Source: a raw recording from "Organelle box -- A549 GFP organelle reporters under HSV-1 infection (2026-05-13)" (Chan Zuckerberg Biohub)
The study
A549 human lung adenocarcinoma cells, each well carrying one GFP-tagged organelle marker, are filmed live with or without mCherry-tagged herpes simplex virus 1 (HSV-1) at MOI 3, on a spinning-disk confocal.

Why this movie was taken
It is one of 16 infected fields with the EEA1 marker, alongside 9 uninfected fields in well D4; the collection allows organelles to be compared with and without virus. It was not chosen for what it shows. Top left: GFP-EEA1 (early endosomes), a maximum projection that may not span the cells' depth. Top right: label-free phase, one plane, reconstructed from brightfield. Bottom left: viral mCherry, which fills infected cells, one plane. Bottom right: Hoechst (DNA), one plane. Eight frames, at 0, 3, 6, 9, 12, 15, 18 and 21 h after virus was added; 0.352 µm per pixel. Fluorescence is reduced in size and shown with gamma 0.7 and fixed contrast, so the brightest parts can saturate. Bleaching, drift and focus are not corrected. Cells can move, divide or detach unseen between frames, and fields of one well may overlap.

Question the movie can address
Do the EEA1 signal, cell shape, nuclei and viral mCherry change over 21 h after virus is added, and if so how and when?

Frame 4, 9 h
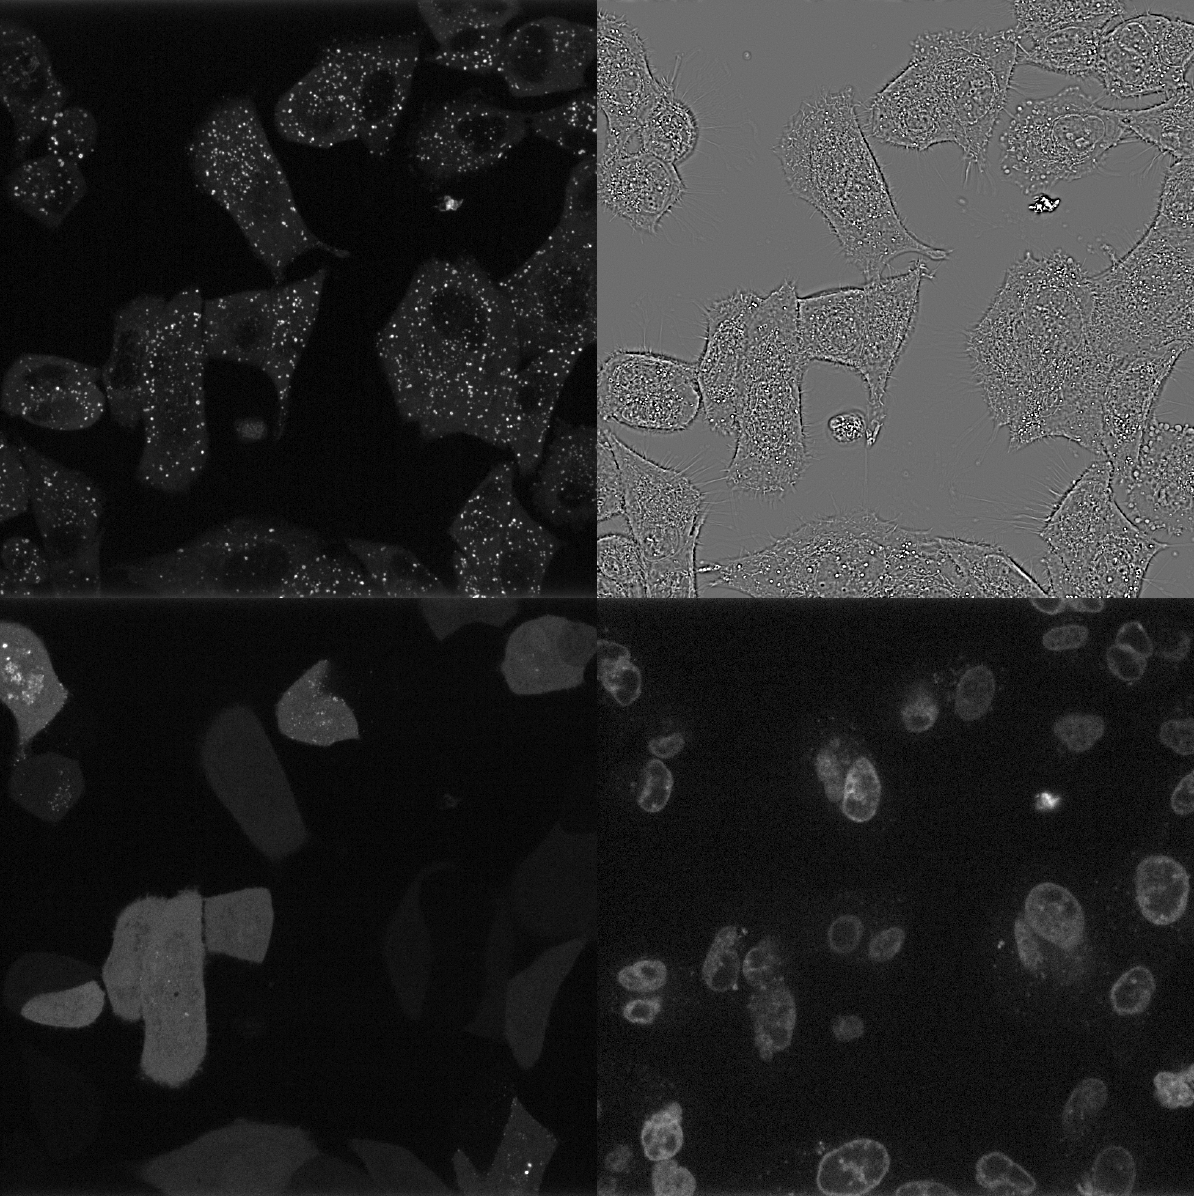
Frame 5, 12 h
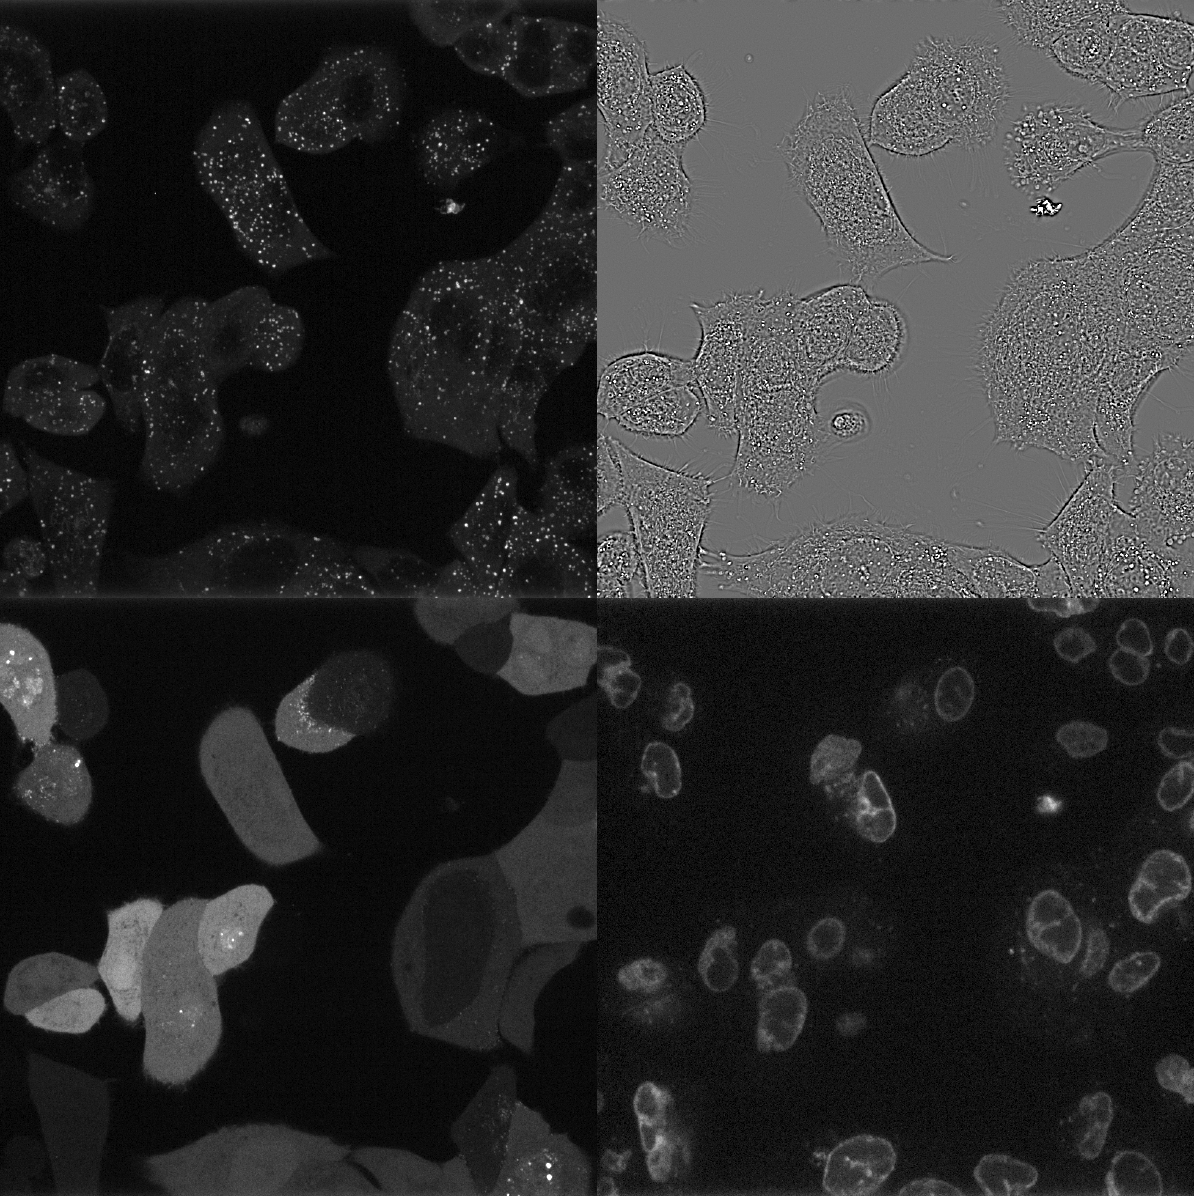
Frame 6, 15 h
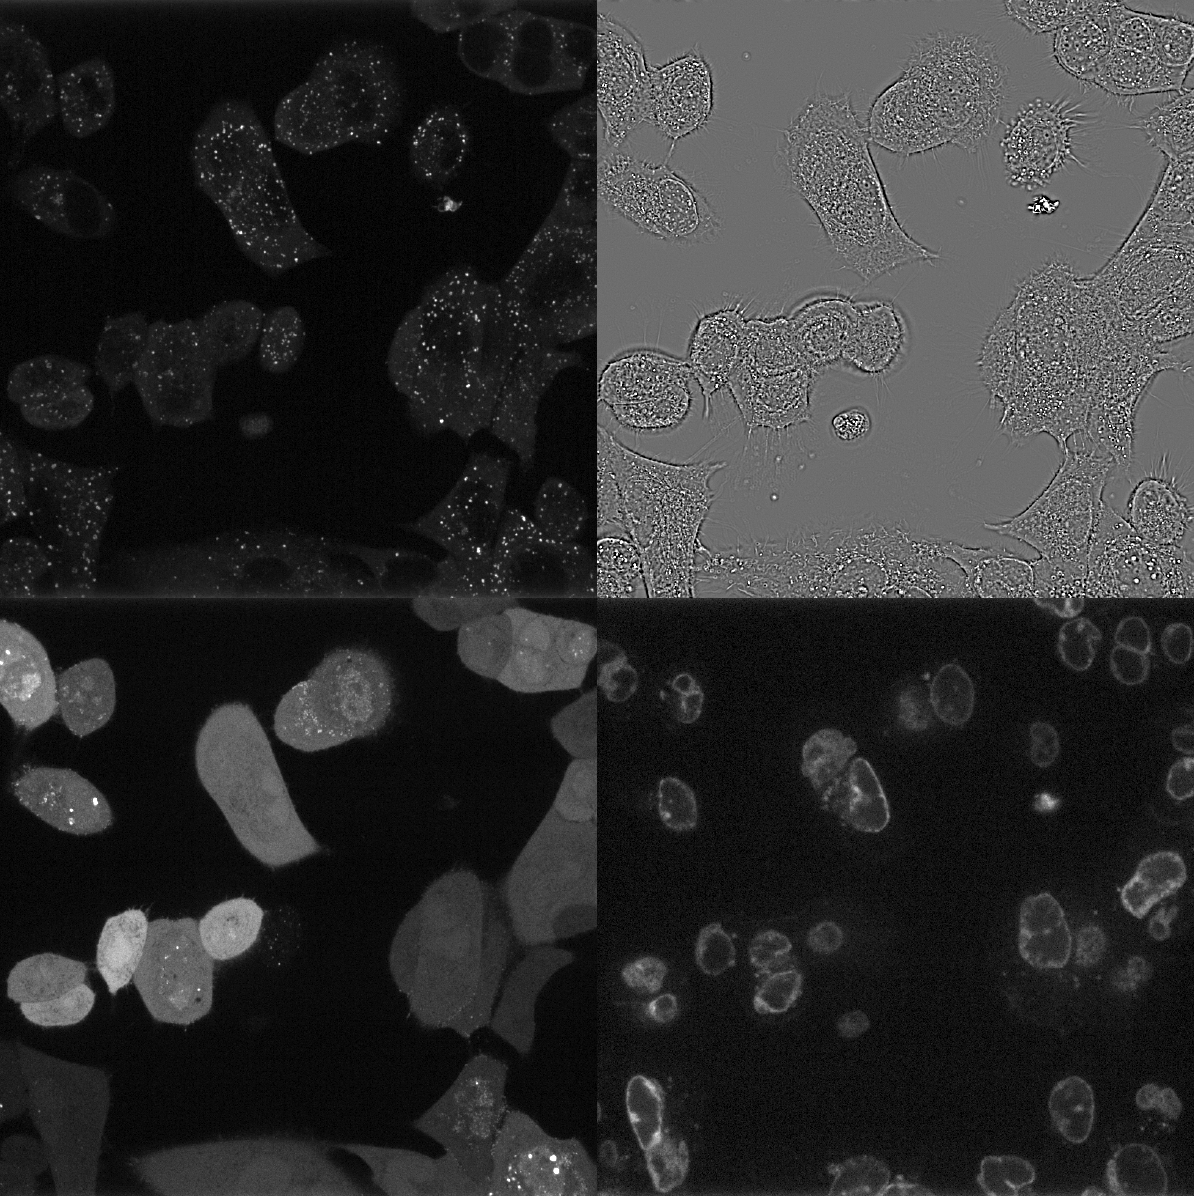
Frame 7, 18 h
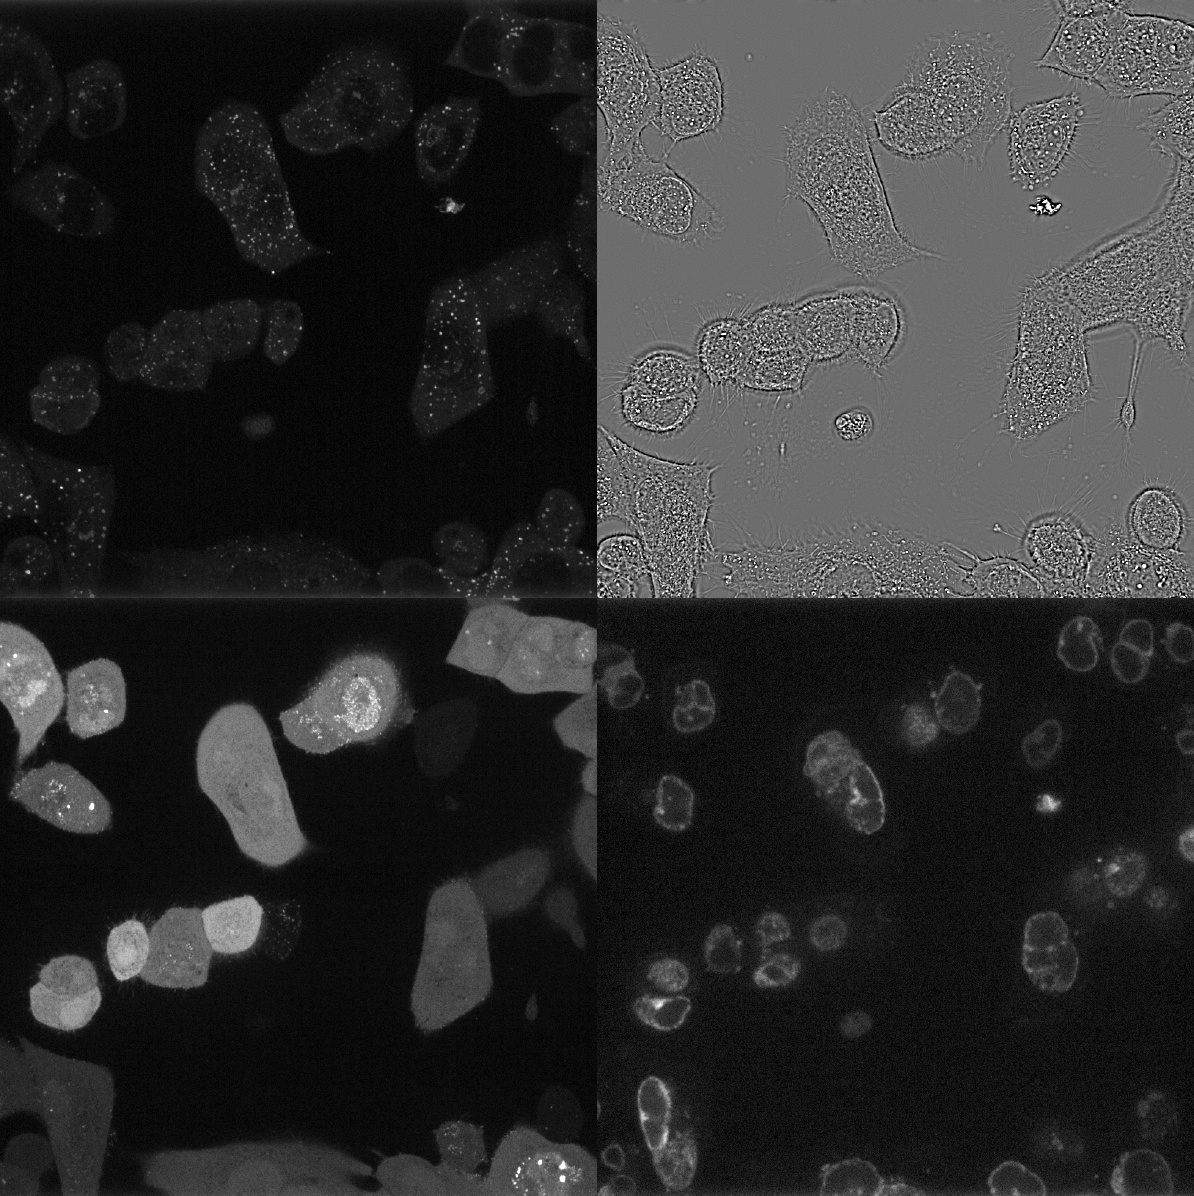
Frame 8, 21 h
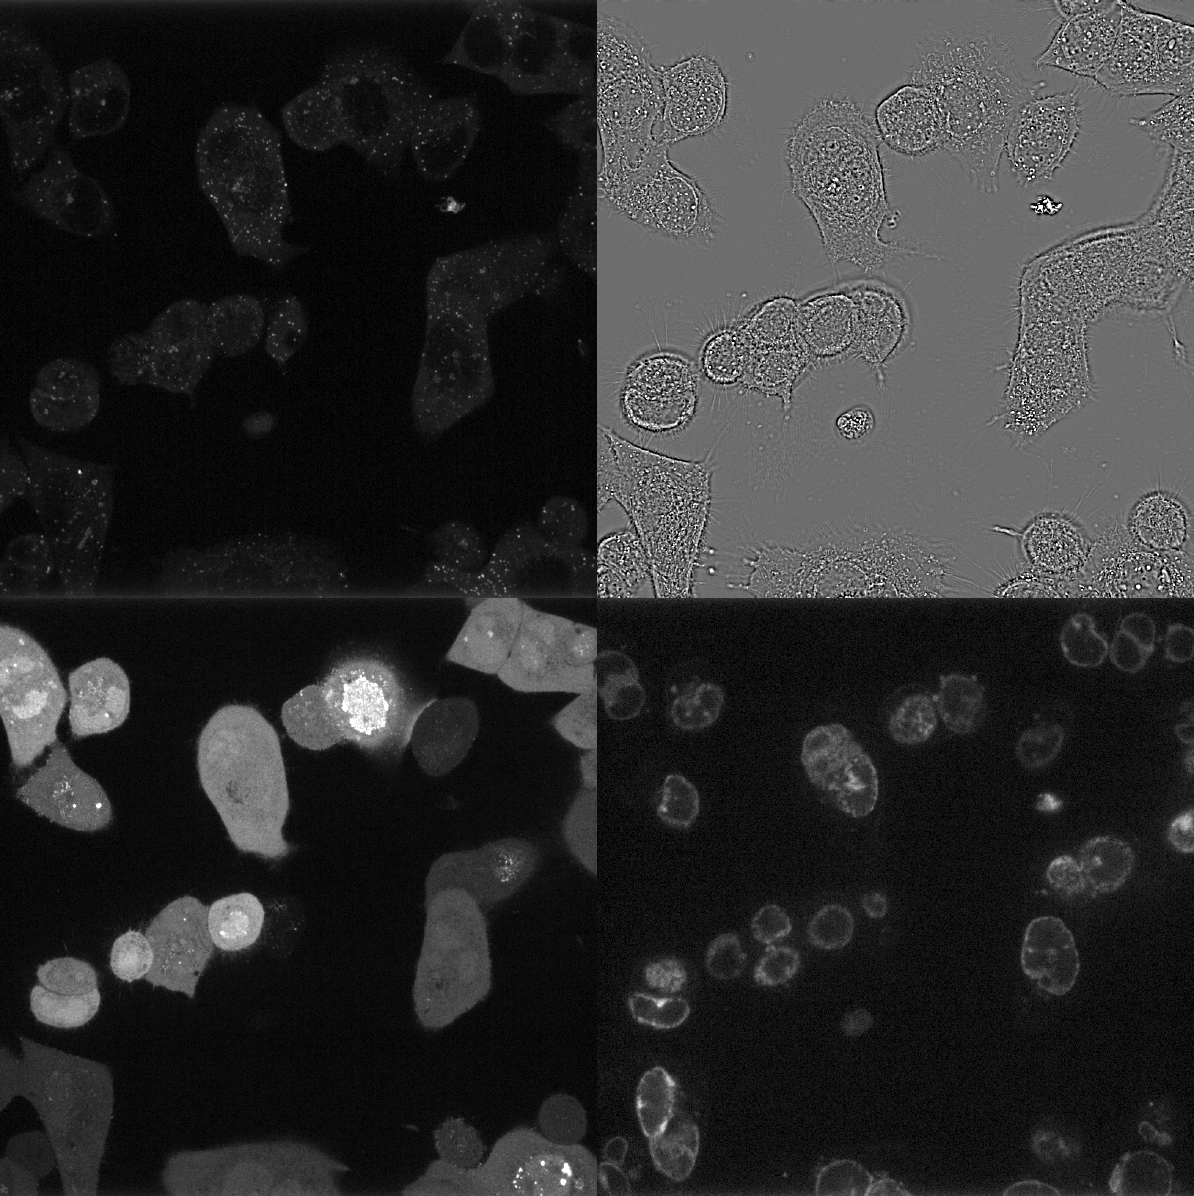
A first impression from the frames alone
A late expresser overtakes its neighbours and builds the densest mCherry mass in the field. This cell is nearly dark at 12 h beside a bright, granule-bearing partner. It shows a granular patch over its nucleus at 15 h and a partly saturated mass there by 21 h, while earlier expressers rise more slowly or level off. Late onset with the steepest accumulation does not fit a simple delay. A large dose passed from the partner, an unusual nuclear assembly state, or aggregation of the tagged protein could each explain it. Its position relative to the nucleus in depth is unknown.

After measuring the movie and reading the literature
Late-lighting infected cell ends with brightest nucleus
One herpes-infected cell that was almost dark at 12 hours had the brightest, clumpiest red viral signal in its field over its own nucleus by 21 hours, but once start times are aligned it rises no faster than the quickest other cells.

This is one cell in one field. In the upper pair, the right-hand cell has no mCherry above background at 9 h and only a faint signal at 12 h, when its partner is already bright and granular. Its nuclear signal then climbs from 0.05 to 0.24, 0.51 and at least 0.82 by 21 h, while the partner's cytoplasm stays at 0.23-0.27. At 21 h it is the only tracked nucleus in this field above 0.6, but 2 of 6 such nuclei in the other infected fields are brighter. The observation holds for its own field.

The mass begins as a granular patch inside the late cell's own Hoechst rim, and at 21 h overlies that nucleus and the hole in the EEA1 projection. An overlying cell should bring EEA1 spots into that hole. The nucleus is therefore the likely site, but mCherry is one plane and depth was not tested. Fixed contrast saturates 15% of its pixels at 21 h, so the final level is a lower bound; saturation cannot create the rise seen by 18 h.

That this 'does not fit a simple delay' is only partly upheld. Aligned to its own start, the cell ranks 4th of 56 at six hours and matches the best of 50 at 8.5 h. An early cell in C_4_9 takes a larger 3 h step, 0.34 against 0.30. Yet late starters are generally slower (rho -0.53 to -0.59), and among those starting at 9 h or later this one ranks 1st of 29, 2nd of 20 or 2nd of 35, depending on the threshold. Two others, one here and one in C_4_10, come close at the 0.05 threshold.

Its texture is its most distinctive feature: granularity is 0.28 against 0.08-0.15 for the other 6 bright nuclei. Dimmer nuclei can be as granular, however, so it is only near the 80th percentile overall.

A dose from the partner was not supported. Of 28 cells dim at 12 h, the 15 near a bright nucleus ended no brighter (p 0.31). Granularity is alike in neighbouring nuclei, but from 15 h this disappears for well-separated ones. Dose itself cannot be measured here.

All infected fields share one well; the uninfected field is dark in mCherry. No paper accompanies the record and the tag is unnamed. The nearest opened paper, PMC3432071, describes grainy and aggregated nuclei with tagged VP26; what is left is one time course ending in such a nucleus. I read it as a vigorous late infection with nuclear accumulation, about 65% likely, aggregation of the tag being the main rival. Unsaturated z-stacks and the tag's identity would settle most of it.

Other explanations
1. A large dose passed from the bright partner (about 10%). Needs counts of incoming virus: not available. For: it touches a granular partner and is granular too; granularity of paired nearest nuclei correlates at 12 h even for nuclei over 55 px apart (r 0.40, p 0.007, 36 pairs). Against: at 15-21 h that correlation vanishes beyond 55 px (r 0.07-0.08, p 0.24-0.33), so shared edges, split nuclei or sister cells may explain it. Of 28 cells dim at 12 h, the 15 near a bright nucleus end no brighter (median 0.12 against 0.10, p 0.31); within those 15, neighbour granularity against final brightness is rho 0.43, p 0.11 (small sample, undecided).
2. Aggregation of the tagged protein, or an unusual nuclear assembly state (about 20%). For: clumpiest of 7 bright nuclei, irregular outline. Against: cytoplasm rises too; other dimmer nuclei are as granular. Needs capsid staining or electron microscopy: not available.
3. Shed material or an overlying cell (about 4%). Against: grows in place within the nuclear outline; EEA1 hole. Needs a z-stack, since mCherry is one plane.
4. Focus, display or tracking artefact (about 1% for the whole effect). Against: stable partner in the same plane; hand and automatic curves agree. Rounding or thickening could still add some brightness.

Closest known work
Nearest: PMC3432071 (opened, passages): fixed HSV-1 cells with tagged VP26 classed as none, single, grainy or aggregated nuclei; aggregation depends on the tag, the cell type and the stage. Same: granular nuclear viral signal. Differs: known tag, fixed cells. Left as new: only one cell followed from late start to the clumpiest bright nucleus.
PMC11347022 (opened, passages): vaccinia single cells; start time does not correlate with slope or maximum. Same: late need not mean weak. Differs: another virus and a reporter; here late starts were on average slower.
PMC10901367 (opened, passages): mCherry-VP26 HSV-1 in single neurons; higher dose gives earlier start. Differs: isolated neurons.
PMC5676043 (opened, passages): live HSV-1; cell state helps decide which cells begin expression. Differs: 12 h, another reporter.
PMC7948757 (opened, passages): HSV-1 at MOI 3, mixed stages at each time. Differs: staging proteins.
PMC12153267 (opened, passages): late protein per cell is highly heterogeneous. Differs: sorted populations.
PMC4810564 (abstract only): superinfection exclusion, relevant to a dose from the partner.

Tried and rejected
- A fixed Hoechst threshold merged the two touching nuclei, so a check's overlap fractions are not used; overlays and hand ellipses are.
- 'Does not fit a simple delay': tested by aligning to start at three thresholds; upheld only for comparison with other late starters, not with all cells.
- Contact with bright cells: no effect found. This test has no positive control and few cells.
- Neighbour granularity: the first result (r 0.49-0.57) counted pairs twice; with each pair once it is 0.33-0.48, and beyond 55 px it remains only at 12 h. It is not used as support for spread.
- Literature on dose from neighbours: no matching case in the search results.

